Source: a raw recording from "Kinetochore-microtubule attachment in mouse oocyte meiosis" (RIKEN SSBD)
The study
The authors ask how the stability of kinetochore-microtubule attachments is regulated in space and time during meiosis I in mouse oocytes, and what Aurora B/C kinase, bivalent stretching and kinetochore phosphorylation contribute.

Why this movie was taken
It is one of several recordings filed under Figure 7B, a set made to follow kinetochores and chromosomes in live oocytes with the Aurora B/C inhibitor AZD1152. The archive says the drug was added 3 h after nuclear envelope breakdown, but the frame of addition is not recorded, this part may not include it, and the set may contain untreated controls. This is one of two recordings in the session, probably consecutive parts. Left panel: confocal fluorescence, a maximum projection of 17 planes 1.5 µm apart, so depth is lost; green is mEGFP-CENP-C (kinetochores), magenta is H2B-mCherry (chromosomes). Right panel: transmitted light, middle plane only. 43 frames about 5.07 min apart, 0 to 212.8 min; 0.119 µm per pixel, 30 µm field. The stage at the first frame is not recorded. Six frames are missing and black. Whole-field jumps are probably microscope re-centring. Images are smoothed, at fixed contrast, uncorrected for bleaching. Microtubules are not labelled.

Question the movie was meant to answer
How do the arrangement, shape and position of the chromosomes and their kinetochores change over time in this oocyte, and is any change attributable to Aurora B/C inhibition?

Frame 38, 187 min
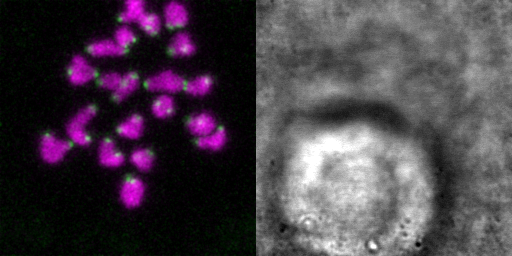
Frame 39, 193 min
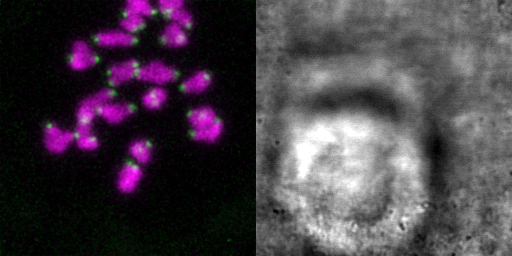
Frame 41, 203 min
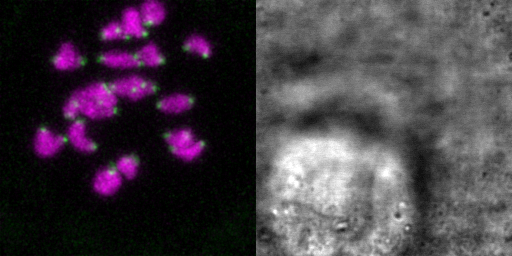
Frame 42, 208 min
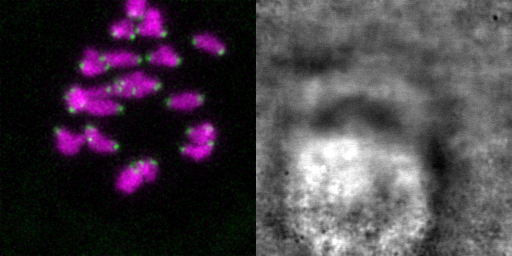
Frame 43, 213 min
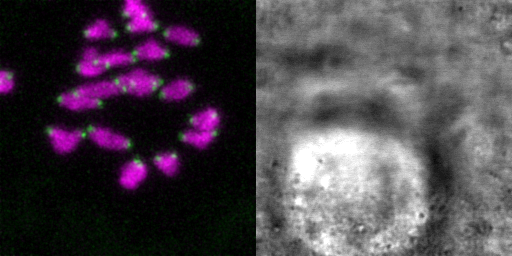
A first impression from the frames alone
One body, probably a bivalent, leaves the aligning group in a single 5 min interval. Seen: at 213 min an H2B body carrying CENP-C lies about 5 µm outside the group at the field edge, while the fanned mass loses its bright overlap and some CENP-C signal and the field hardly shifts. Inference: a bivalent was expelled about 8 µm along the axis just as most others gained stretch. It could be poleward transport after one-sided attachment, loss of a weak link, or a homologue separated early. The visible focus seems to lie toward the group rather than on the leading side, which fits simple kinetochore-led pulling poorly, but the field cuts the body. Late expulsion without the inhibitor would matter as a baseline for attachment errors.

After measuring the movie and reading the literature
One chromosome pair jumps away from the group
In one mouse egg cell, one chromosome body, probably a whole pair, moved about 8 micrometres out of the group within one five-minute interval; an ordinary pull toward one spindle pole before correct attachment is the likeliest cause, but that cause was not tested.

What pulled or pushed this chromosome was not tested: no microtubules, poles or z-stacks were available, and the recording ends on the event. What is seen is one displacement, in 1 of 4 oocytes opened.

As the chromosome pairs begin to stretch and line up, a chromatin body with CENP-C appears at the left edge in the last frame, where frames 30-42 show only background. It stands 5.4 um from its nearest neighbour; no other frame of this movie has a gap above 3.2 um. By nearest matching it is 1 of 328 body-steps, 9.4 um against a next largest of 4.1 um. The field moved under half a micrometre, and the previous frame saw slightly further left, so drift is excluded.

The projection cannot create this body, but it can mislead about its origin. That rests on balance: in boxes shifted with the drift, the fanned mass loses 209-276 H2B units, about one single body (173-271), while control groups gain 5-15%. It also loses two or three CENP-C foci at all but the lowest thresholds. The rods left behind still have foci at both ends. An intact bivalent is therefore likelier than a separated homologue. Maximum projection is not additive, and the body is cut at full width, with a second focus that fades at high threshold, so this is not proof.

Taking the lost foci as its own, it moved about 7.6 um in 5 min, roughly along the axis of its stretched neighbours. In frames 41-42 the vanishing foci seem to lie on the departure side, which weakens the first reader's argument that a group-side focus excludes kinetochore-led pulling. Against my reading, that group-side focus is real, and another body with both foci on one side, 1 of 6 scored, does not jump. I favour poleward transport of a not yet bi-oriented bivalent at about 60%, with a passive push or lost attachment next.

The envelope breaks down at about 41-51 min, so the event probably precedes the inhibitor and should not be credited to it.

None of 3 other movies repeats it in the same context. L19 has a 4 um outward move and wide gaps, in scattered chromosomes without a plate; L6 has a leaning bivalent that rejoins.

The source was read only as an abstract. The nearest paper opened, PMC4507009, describes fast pole-to-pole moves of univalents, over 10 um in 15 min. What is left is one measured instance of a known kind of behaviour, of low interest.

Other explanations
1. Loss of a weak or lateral attachment, or a passive push by the elongating spindle: FOR, a focus on the group side in 43; same-side foci are not specific. AGAINST, size and axial direction of the step. About 22%.
2. A homologue or univalent separated early: FOR, univalents make fast pole-to-pole moves (PMC4507009), the body is cut and its second focus is weak at high threshold. AGAINST, H2B loss of 209-276, a whole-body amount, and rods left in the mass still with foci at both ends. Overlap in a projection makes this evidence moderate. About 9%.
3. Body entered from outside field or depth while another body in the mass was hidden: needs two coincident events; stack depth is 25.5 um. About 6%.
4. Drift, splice or display artefact: excluded by registration and persistence of the other bodies. About 1%.
5. Other, including early drug effect. About 2%.

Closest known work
NEAREST, PMC4507009 (passages read; Sakakibara et al. 2015): same kind of markers and stack geometry, 3-min intervals. After bivalents hyperstretch and separate, homologous kinetochores oscillate between poles at increased speed; the start of independent movement is defined by over 10 um within 15 min. Same: fast axis-directed move. Differs: univalents, after metaphase entry; here probably an intact bivalent during early stretching. Left as new: only one instance of a fast move by a probable bivalent at this stage.
PMC12457643 (passages read; Kif11): congression to the prometaphase belt, stretching with spindle elongation, monopolar and merotelic attachments scored; no single expulsion in the passages read.
Kitajima et al. 2011 (cited in both, not opened): error-prone biorientation by kinetochore tracking; a lead that may well contain such excursions.
PMC2615114 (abstract only): oscillating achiasmate chromosomes in Drosophila prometaphase I.
PMC12540835 (abstract only): congression of polar chromosomes, CENP-E and Aurora kinases; oocytes not mentioned in the abstract.

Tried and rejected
Drift as cause: rejected by registration. Fixed boxes for the H2B balance (294): replaced by registered boxes (209-276). Rate of jumps across movies: not claimed; in L9 and L19 large matched steps are mixed with merging peaks, field cuts and mis-registration. Component gap as a cross-movie measure: highlights frame 43 here, but larger gaps of 7-13 um are common in scattered L19. Total focus count: too noisy (42-66 per frame). Same-side foci as a predictor of the jump: not specific. Body's return in the '_2_' movies: not this oocyte.

